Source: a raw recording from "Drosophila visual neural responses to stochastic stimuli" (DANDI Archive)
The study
The authors image neurons of the motion-detection circuit in the optic lobe of living Drosophila. Direction-selective T4 (light edges) and T5 (dark edges) cells compare signals from neighbouring points in space; T4 receives excitation from Mi1 and Tm3 and inhibition from Mi4 and the amacrine cell CT1. Single cell types are manipulated to ask how input timing relates to speed tuning.

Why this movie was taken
It is one recording of many, not chosen for what it shows, and may be uneventful. Female fly, T4T5_GC6f_CT1_TNT: tetanus toxin blocks synaptic output of CT1; T4 and T5 carry GCaMP6f (brighter when calcium rises). Two-photon, 930 nm. Left: fluorescence. Right: dF/F against each pixel's 25th percentile in the clip, -52.2% (black) to +711.7% (white). 195 frames, 0 to 59.69 s, about 0.31 s apart, each averaging 4 raw frames (13 Hz; the header's 3 Hz is taken to be an error); only the first 780 of 12762 raw frames. Visual stimuli were used in the session, but their content and times in this clip are not stored. Stripes or uniform flicker are probably stray stimulus light; motion correction can leave black margins and jumps. Scale not recorded; orientation may be rotated or mirrored.

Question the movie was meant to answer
When CT1 output is blocked, does T4/T5 calcium change during the session, where, when and by how much?

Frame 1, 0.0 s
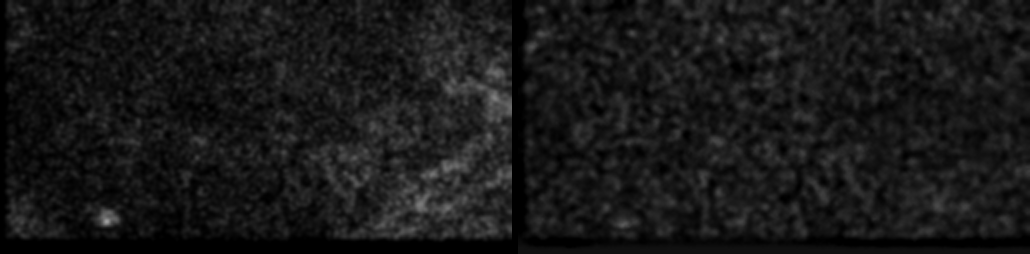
T4 and T5 neurons turn local changes in light into direction-selective signals. T4 dendrites in the medulla receive excitation from Mi1 and Tm3 and inhibition from Mi4 and CT1. T5 dendrites in the lobula do the matching job for dark edges, and CT1 also contacts them there. Other work shows that both cell types send axons into four lobula plate layers, each tuned to one direction of motion. CT1 is a single wide-field GABAergic cell whose many terminals act almost independently, each probably supplying inhibition to its own point in visual space. Tetanus toxin cleaves neuronal synaptobrevin, so CT1 can still be depolarised but should no longer release transmitter. The experiment asks how T4/T5 respond without that inhibition; losing it could enlarge responses or weaken their direction and speed tuning.

For now the T4/T5 population looks close to rest. GCaMP6f is faint over most of the field and stronger in oblique bands of neuropil at one side, probably layered axon terminals or dendrites, though the frame cannot settle which. One compact bright spot lies apart from them, perhaps a neurite or bouton. The dF/F map shows only noise-like grain, with a slight rise at that spot, so no coordinated calcium response is evident yet.

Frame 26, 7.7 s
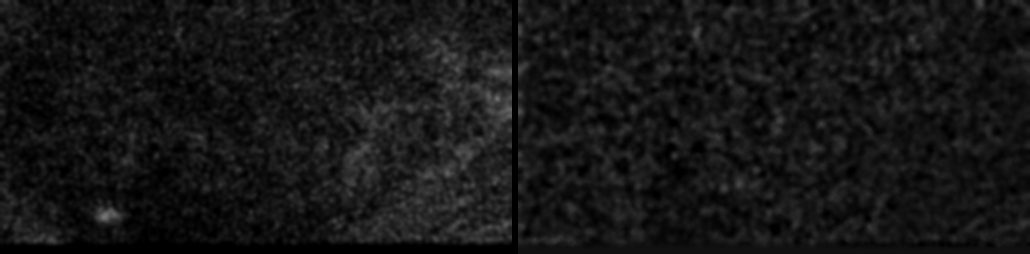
The T4/T5 population settles to rest after one brief calcium rise at the very start. At 0.3 s the oblique bands reach roughly 100% dF/F on average, halve by 0.6 s and are back near background by about 1 s. Fine neurites along the bands brighten most, so a few cells probably took up calcium for a moment, although the whole field also lightens slightly in that frame. After that the bands keep only their faint GCaMP6f signal. The isolated spot has slightly raised dF/F at 0 and 1.2 s that is gone by 2.5 s, which could be a small calcium decline in one neurite or bouton, or simply movement.

The quiet from 1 to 7.7 s suggests that blocking CT1 output does not by itself drive T4/T5 into strong, synchronised calcium entry. Losing an inhibitory input probably matters most when Mi1 and Tm3, or the matching T5 inputs, deliver excitation. Whether a stimulus was on here is unknown, and small responses in single terminals could be hidden in the noise, so the quiet says nothing yet about CT1's role in motion tuning.

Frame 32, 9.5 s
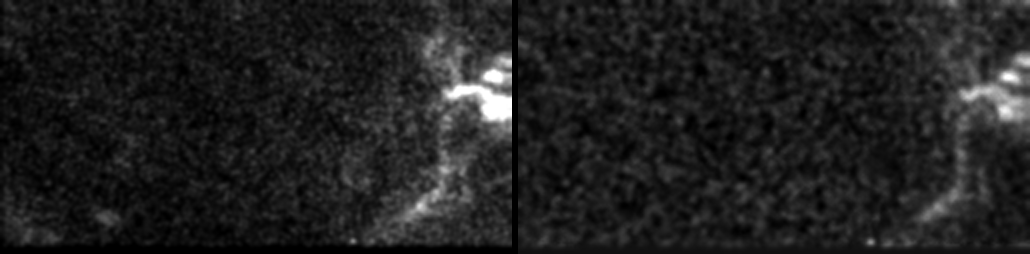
A small group of T4/T5 processes has just taken up calcium strongly, the first clear response in the clip. GCaMP6f hints at a rise in one short neurite at 8.9 s. By 9.2 s the neurite, its swollen neighbours and the oblique band all brighten, and by 9.5 s the swellings reach roughly several hundred percent dF/F. A thin process between them and the band also lights up, more weakly. The swellings are probably synaptic boutons, where voltage-gated channels would admit most calcium, and the thin link perhaps their axon.

The rest of the field stays quiet, which suggests local drive to one or a few cells, perhaps an edge crossing their receptive fields, though spontaneous activity is possible. The isolated spot dims meanwhile, so a slight focus shift may contribute, but it would not easily explain so large and steep a rise. Without a control, the size cannot be credited to lost CT1 inhibition.

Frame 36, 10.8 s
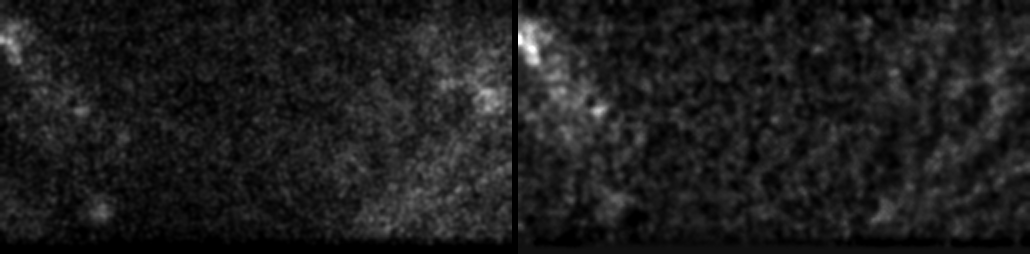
The first T4/T5 group is shedding its calcium load while a second group, at the opposite edge of the field, begins to rise. The boutons stay at their peak from 9.5 to 9.8 s, then fall by more than half by 10.5 s and to about a quarter of peak by 10.8 s. A fall over about a second fits a brief bout of calcium entry, followed by pumping and buffering and smoothed by GCaMP6f's own decay. The link to the oblique band fades by 10.5 s, before the boutons do, as expected if it took up less calcium.

The second group is barely hinted at by 10.2 s, clear at 10.5 s and stronger at 10.8 s, with a weaker, diffuse rise in the neuropil beside it. The signal does not travel between the two groups: it jumps across a strip of neuropil that stays quiet. So the first group is probably not the previous step of a moving edge, but cells with other receptive fields, another layer, or a response to the start of a stimulus. The tissue also shifts and the first band blurs around 10.5 s, so movement into or out of the focal plane may account for part of both changes.

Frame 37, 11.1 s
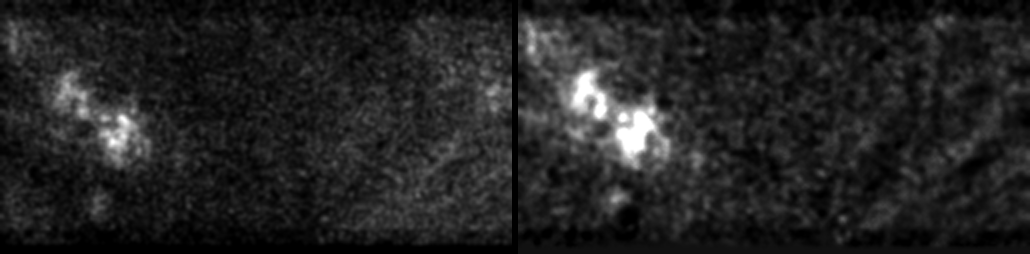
A third group of T4/T5 processes has taken up calcium abruptly, while the second group starts to decline. Two adjoining clusters, inward from the second group along the same diagonal strip of neuropil, go from weakly raised to the top of the dF/F scale, around 700%, within 0.3 s. Only small puncta there were raised at 10.8 s, while the second group still averages well over half its 10.8 s level. The clusters are lobed, with dark gaps, as expected if they are packed boutons or fine dendritic branches of a few cells, with silent or unlabelled processes between them.

Activity stepping along one strip is the pattern an edge crossing neighbouring receptive fields would give, since these neuropils are retinotopic, but unrelated spontaneous bursts remain possible. The isolated spot shifts and dims, so the tissue moved. Sideways movement cannot carry the second group here, because the spot moved the opposite way, but a focus change could exaggerate the rise. Without a control, CT1's contribution remains open.

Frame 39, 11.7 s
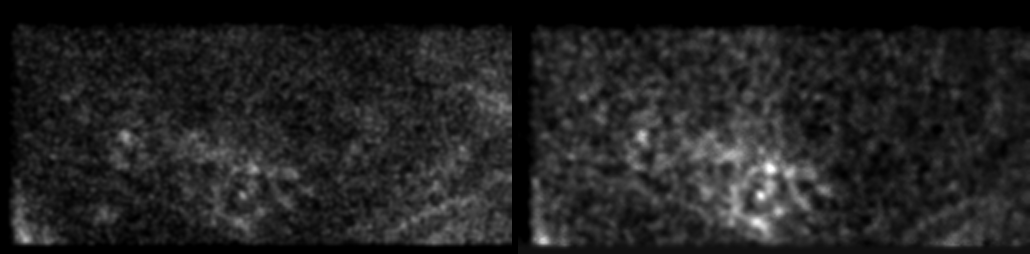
The signal sweeps on along the same strip of T4/T5 neuropil, each stretch loading calcium as the one behind it clears. The outer cluster, above 700% dF/F at 11.1 s, is only a faint ring by 11.4 s. Its inner neighbour shrinks to a few bright lobes, then to a small spot by 11.7 s. Further inward, diffuse neuropil brightens at 11.4 s, and by 11.7 s the front is a weaker, broader mesh of rings and puncta. The front advances by broadly similar steps from frame to frame, as an edge moving at constant speed across a retinotopic map would make it do.

Most of the outer cluster's signal goes in 0.3 s, fast beside the first group's one-second decay, so tissue movement probably deepens that fall. The rings are perhaps cytoplasm around unlabelled nuclei, or neurites around silent processes. The tissue shifts strongly here, but the isolated spot stays within a few per cent of the field's width of its usual place, far less than the front travels. Movement can therefore change how bright each step looks, but does not readily explain a steady advance. The neuropil in the far corner also begins to brighten at 11.7 s, perhaps another part or layer of the map driven at the same time.

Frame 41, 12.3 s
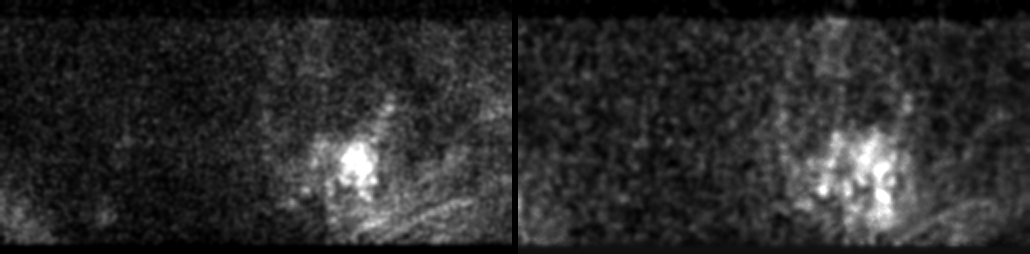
The active zone keeps advancing through the T4/T5 neuropil, now reaching processes beside the oblique bands, and takes up calcium in earnest there. By 12.0 s the inner mesh gives way to a broader, diffuse patch nearer the bands. By 12.3 s that patch holds a compact, very bright core and several swellings near the top of the dF/F scale. A beaded process leading away from the core also brightens, perhaps a neurite of the same cells, while the sites active before it fall quiet.

The far-corner neuropil peaks at 12.0 s, at about 200% dF/F, as the front crosses the middle of the strip. It may be a second layer or neuropil mapping the same part of visual space. The isolated spot dims at 12.0 s and returns by 12.3 s close to its earlier place, so focus wavers while the active zone keeps moving one way. That suits successive cells driven as an edge crosses neighbouring receptive fields. The bands themselves sharpen too, however, so refocusing may inflate the rise. Without a control CT1's contribution stays open.

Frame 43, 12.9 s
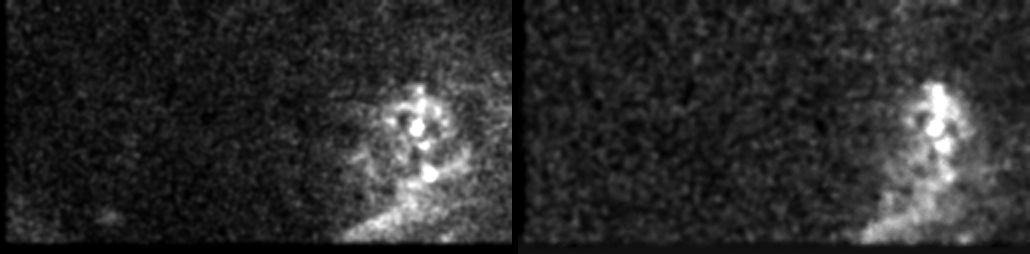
The active zone moves a step further through the T4/T5 neuropil, and calcium rises strongly in processes beyond the 12.3 s core. By 12.6 s the core has broken into separate puncta, joined by a new group of swellings on its far side. By 12.9 s these new processes form a compact chain near the top of the dF/F scale, while the earlier puncta fade to a diffuse haze. The swellings are probably boutons or dendritic branch points, with silent or unlabelled processes in the dark gaps between them.

The adjoining oblique band also brightens, with a moderate dF/F rise, perhaps because it carries neurites of the same cells. The isolated spot barely moves sideways, so lateral drift cannot explain the advance. That favours sequential recruitment, as an edge crossing neighbouring receptive fields would produce, but the abrupt change in texture still allows a focus shift. How lost CT1 inhibition shapes this remains untested here.

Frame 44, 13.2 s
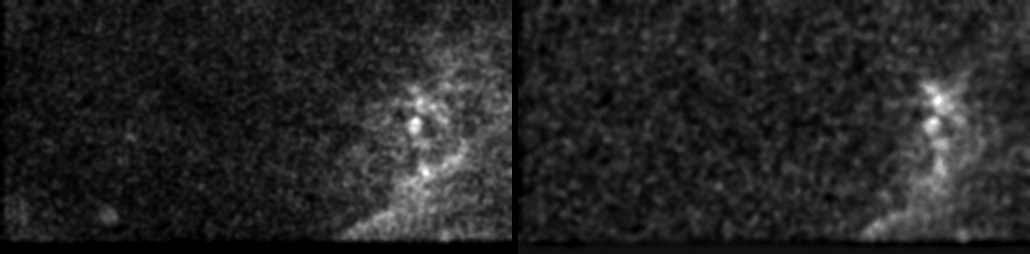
The most recently active T4/T5 processes are now clearing calcium, and no new group takes over, so the advance stalls here. The chain that sat near the top of the dF/F scale at 12.9 s dims along its length, but its swellings stay in place as separate puncta, the brightest still several hundred percent up. The adjoining oblique band and the haze around the chain fade too. Voltage-gated entry has probably slowed, leaving pumps and buffers to lower calcium while GCaMP6f unbinds.

This partial fall in place resembles the first group's decay more than the near-complete losses around 11.4 s. The isolated spot keeps its position and is slightly clearer, so gross sideways drift is unlikely, though a small focus change could still deepen the drop. An edge leaving these receptive fields would produce such a decline, as would the end of a spontaneous bout. Whether lost CT1 inhibition prolongs the response cannot be judged without a control.

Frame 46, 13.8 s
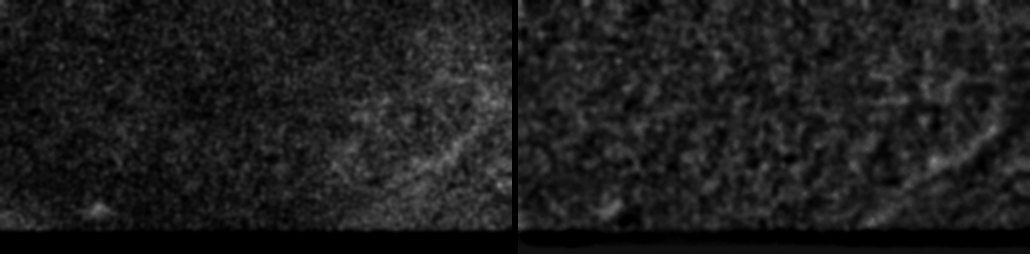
The T4/T5 population has returned almost to rest, ending a bout of activity that lasted about 4.5 s, of which the sweep along the strip took about 3 s. The swellings farthest from the oblique band lose most of their signal by 13.5 s, while the one beside the band stays moderately raised, and by 13.8 s only a weak trace of it remains. From the peak near 12.9 s the fall takes just under a second, much like the first group's, so calcium extrusion and GCaMP6f unbinding could account for it. A thin line along the band still shows slightly raised dF/F, but the tissue has shifted: the isolated spot now has paired bright and dark sides, so the line is probably the displaced band edge, not new calcium entry.

The drive was probably visual. In five other flies of this dataset, among them a genetic control, T4/T5 calcium also peaks between about 10.5 and 13.8 s of the clip, which independent spontaneous bursts would not do. The diffuse background also rose during this bout and stays higher across bright and dim tissue alike, as stray light from a brightening screen would, so a bright edge is the likely stimulus. The quick return suggests that silencing CT1 does not leave these cells persistently active.

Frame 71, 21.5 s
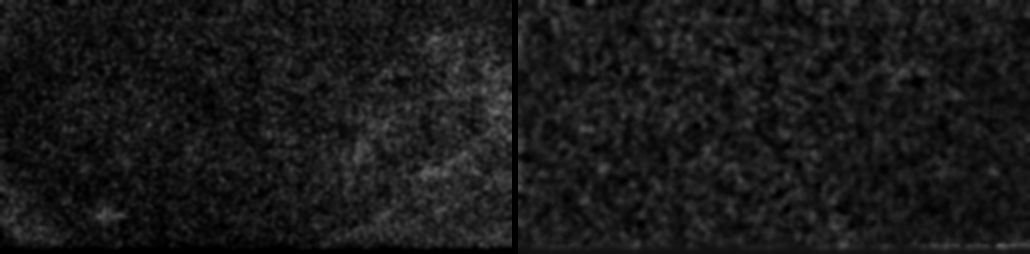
The T4/T5 population settles back to rest after one small, brief calcium rise along the way. At 14.8 s a hooked row of puncta beside the oblique band, at the site where the bout ended, brightens in both GCaMP6f and dF/F, with single puncta near 400% but the group as a whole about a quarter of its earlier peak. A short stretch of the band lights up with it. The row is dimmer by 15.1 s and near background by 15.4 s. The isolated spot is at its usual place at 14.8 s, so this is probably real calcium entry into a few boutons or branch points, a weak tail of the earlier bout. Fainter flickers at the same site until about 17 s come while the tissue is displaced and cannot be trusted.

The raised line along the band fades by 19.1 to 20.3 s, together with the paired bright and dark sides of the isolated spot, as the tissue moves back. That supports reading the line as a displaced band edge rather than lingering calcium. The later quiet suggests that cells lacking CT1 output can stay near rest for seconds after strong activity.

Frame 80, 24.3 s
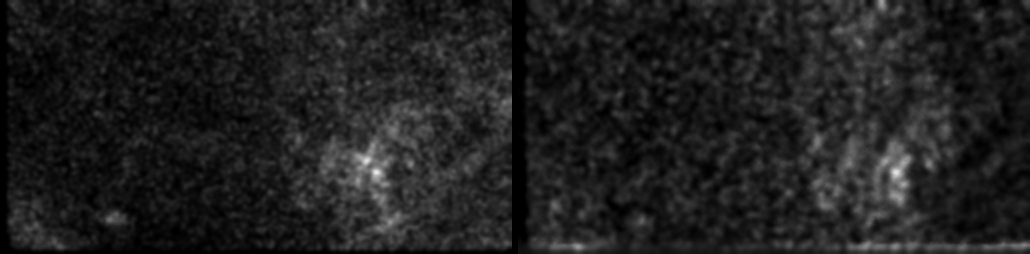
A second bout of calcium entry is starting in the T4/T5 neuropil, again moving toward the oblique bands. The cells stay near rest until 22.8 s. By 23.4 s a weak, diffuse rise appears about a third of the way along the strip, and by 24.0 s that site has quietened while a broader patch nearer the bands brightens. By 24.3 s the activity has sharpened into a beaded core several hundred percent up, probably boutons or fine branches, within a fainter, elongated zone that crosses the field. The far-corner neuropil peaks at about 115% near 23.7 s and then fades, while the front crosses the middle of the field, as it did in the first bout, so it is perhaps a separate layer or part of the map seeing the same place.

A repeat in the same direction, with an extended front, suits an edge crossing neighbouring receptive fields. Three of five other flies in this dataset are also active at 23 to 24.3 s of their clips, so a shared visual stimulus is a better explanation than spontaneous bursts. The tissue shifts at 24.3 s, however, and refocusing could sharpen the core. Without a matched comparison, CT1's share is not settled.

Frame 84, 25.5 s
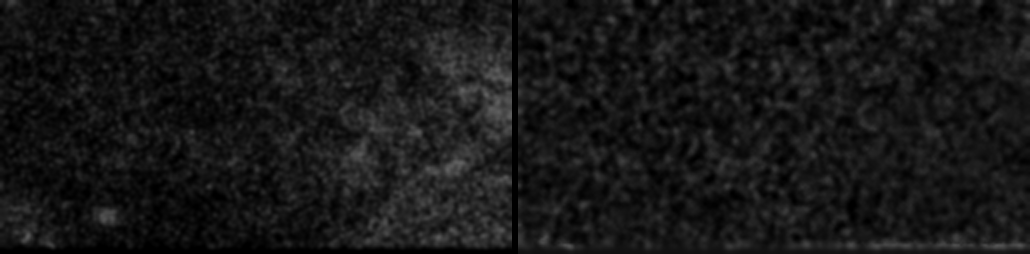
The second bout takes one more step toward the oblique bands, peaks and ends. By 24.6 s the earlier core has sunk to haze, and a column of T4/T5 swellings nearer the bands has filled with calcium, one of them near the top of the dF/F scale. They lie where the first bout ended, so probably the same processes were driven again. The swellings curve around a dark gap, probably silent or unlabelled processes. By 24.9 s this group has lost about a third of its signal in place, and by 25.2 s only a trace remains, so extrusion and GCaMP6f unbinding probably follow brief entry.

The front covers the same stretch of strip in about 1.3 s, against about 1.6 s in the first bout, so an edge need have moved little or no faster. This bout is shorter because its outer part is hardly recruited and it lacks the first bout's opening group. The diffuse background drops during it, as if the screen darkened, so the likely stimulus is a dark edge, which other work shows drives T5 (PMC7069908). A thin line along the band rises at 24.6 s, perhaps neurites or a displaced edge. Cells again return to rest without CT1 output.

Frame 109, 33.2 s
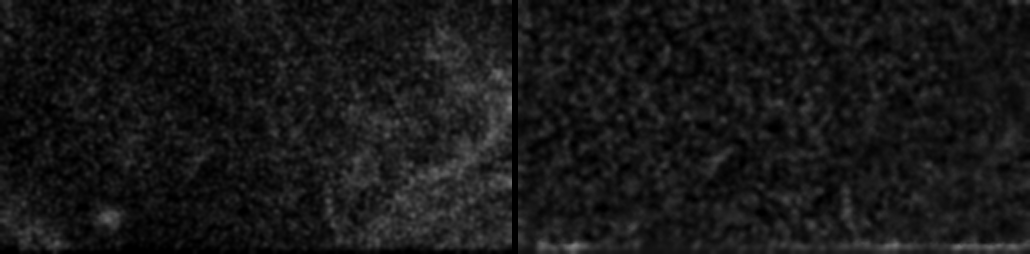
The T4/T5 population stays near rest for almost 8 s, and only at the end do two fine processes hint at a rise. From 26.8 to 32.0 s the neuropil keeps its faint resting GCaMP6f, and no group takes up calcium as in the two bouts. The isolated spot has slightly raised dF/F at 28.0 s that is gone by 29.5 s, too small and brief to separate from movement.

By 33.2 s a short oblique neurite midway across the field and a thin line of puncta at the edge of the banded neuropil are faintly brighter in both GCaMP6f and dF/F. They could mark the start of calcium entry, as a single neurite did at 8.9 s. The oblique band also sharpens, so refocusing could equally bring them into view. The long quiet again suggests that losing CT1 output does not by itself keep these cells active, although small responses could be lost in the noise.

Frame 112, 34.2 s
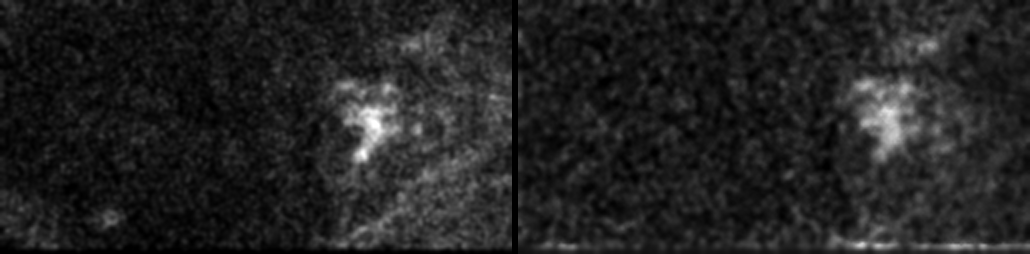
A third bout of calcium entry begins in the T4/T5 neuropil, and this time it starts at the oblique bands. The two fine processes seen at 33.2 s are gone by 33.5 s, when the band itself rises, together with a long, thin process midway across the field and the far-corner neuropil. The band peaks near 33.8 s at about 90% dF/F and is still raised at 34.2 s, so several of its neurites probably took up calcium. A small spot beyond the coming site, and haze in the neuropil next to the bands, also begin to rise at 33.8 s. By 34.2 s a branched group beside the bands reaches roughly 500% dF/F, and the spot has grown into a weaker second patch.

The lobes are probably packed boutons or dendritic branches of several cells driven together. The isolated spot hardly moves, so sideways drift cannot explain the rise, though a focus change could sharpen it. With the bands rising first and the branched group after them, activity seems to be moving away from the bands, opposite to the first two bouts, although one step cannot settle that. The band also rose just before the first bout's sweep, so it may signal the start of a stimulus. CT1's contribution cannot be judged without a matched comparison.

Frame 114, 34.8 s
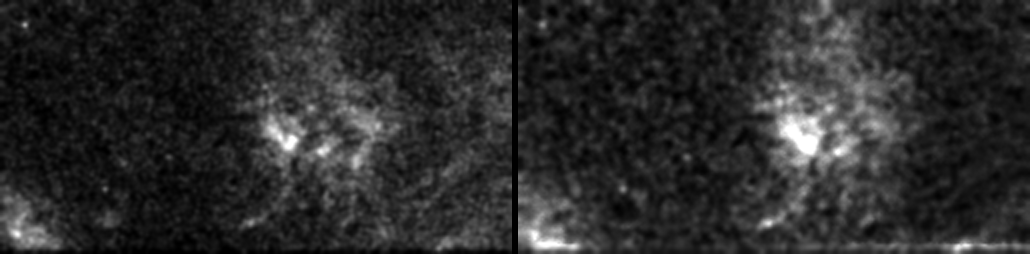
The third bout is moving away from the oblique bands, against the direction of the first two. The branched T4/T5 group beside the bands keeps loading calcium until 34.5 s, its core passing the top of the dF/F scale. A few puncta farther from the bands have joined by then. By 34.8 s these have become a new saturated core, while the first group fades to a patchy mesh. Each core has a thin process leading away, probably a neurite of its own cells that also takes up calcium.

A reversed sequence would suit an edge moving the opposite way across the retinotopic map, and the new core does not refill the row used before: it lies beside it, displaced across the strip, so differently tuned cells are probably responding. All five other flies examined also peak at 33.8 to 34.8 s of their clips, which makes a shared visual stimulus likely. The far-corner neuropil brightens strongly at 34.8 s, to over 300% on average, while the isolated spot hardly changes. As in the earlier bouts, it does so as the front crosses mid-field, so a real response at the same place in the map is more likely than refocusing. CT1's contribution still cannot be separated.

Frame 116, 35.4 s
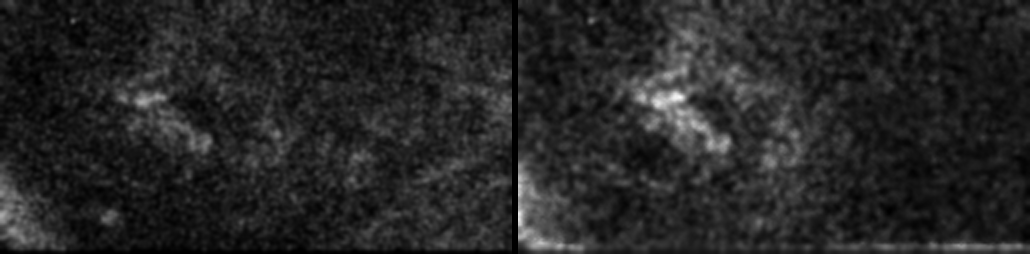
The third bout sweeps on through the T4/T5 neuropil, away from the oblique bands, with each group loading calcium as the one behind it clears. By 35.1 s the saturated core has softened into a larger, dimmer mesh, its thin process is still raised, and a small process farther on begins to brighten. By 35.4 s an elongated chain of swellings there is several hundred percent up, while the old core is reduced to weak puncta and its process is near rest.

The isolated spot keeps its place, so sideways drift cannot explain this advance. The chain again lies on a row parallel to the one that carried the first two bouts, not on it. Opposite sequences on neighbouring rows are what lobula plate layers would give, since other work finds T4/T5 axons of one preferred direction in each layer (PMC7069908). If this strip is lobula plate, its swellings are axon terminals, and much of the direction selectivity survives without CT1 output; neighbouring dendritic territories could look similar. The far-corner neuropil peaks at about 400% at 35.1 s and halves by 35.4 s, in step with the front. The diffuse background rises during this bout, as in the first, so a bright edge is the likely stimulus.

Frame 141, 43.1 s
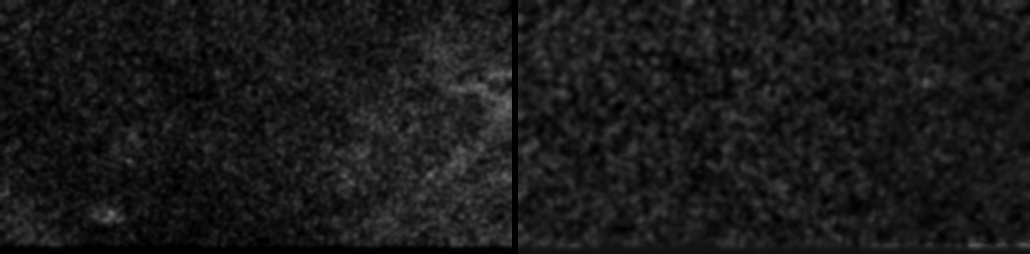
The third bout runs on to the far edge of the T4/T5 strip, then ends, and the population stays near rest for about 6.5 s. At 35.7 s two elongated chains of swellings near that edge fill to the top of the dF/F scale. By 36.0 s only the outermost remain strongly raised, by 36.3 s there is a faint trace at the edge, and by 36.6 s the strip is indistinguishable from background. The sweep has thus crossed the whole strip, from the oblique bands to the opposite edge, at a pace much like the first bout's, as an edge travelling the other way would make it. Each site clears within about a second, as calcium extrusion and GCaMP6f unbinding would allow.

The far-corner neuropil falls from about 80% at 35.7 s to near rest by 36.6 s while the isolated spot stays about as clear, so refocusing is an unlikely cause and a real response in another part of the map more likely.

At 37.8 s a short branched neurite beside the oblique band is slightly raised, then gone by 39.4 s: perhaps a small calcium entry in one cell, or a process passing through focus. A similar neurite at 43.1 s has almost no dF/F rise. Quiet between bouts again suggests that lost CT1 output alone does not sustain activity.

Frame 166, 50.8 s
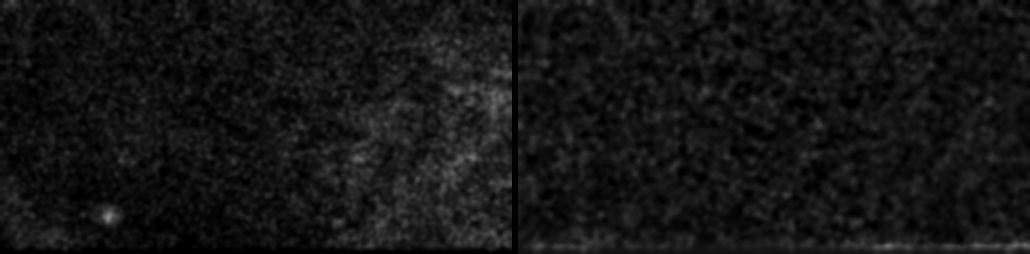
A fourth, much weaker sweep of calcium entry crosses the T4/T5 neuropil, again away from the oblique bands. At 46.5 s a small patch midway across the field starts to rise; it peaks at 46.8 s at some 80% dF/F on average. The rise passes to the neighbouring neuropil at 47.1 and 47.4 s, reaches the outer part of the strip as a diffuse patch by 47.7 s, and leaves only a trace near the edge at 48.0 s before it is gone. It follows the row used by the third bout at about the same pace, at roughly a fifth of that bout's strength, so probably the same cells, or others ending in the same layer, took up calcium briefly. The isolated spot hardly moves, so sideways drift is unlikely.

The diffuse background drops over these seconds, as in the second bout, so a dark edge moving the third bout's way is the likely drive. Three of five other flies respond clearly at 45.8 to 46.6 s of their clips, which supports a shared stimulus. The weak bright-to-dark contrast may reflect which cells this plane holds.

A faint neurite beside the oblique band at 44.3 s is too slight to separate from movement. Rest resumes without CT1 output, which shows again that its loss alone does not sustain activity.

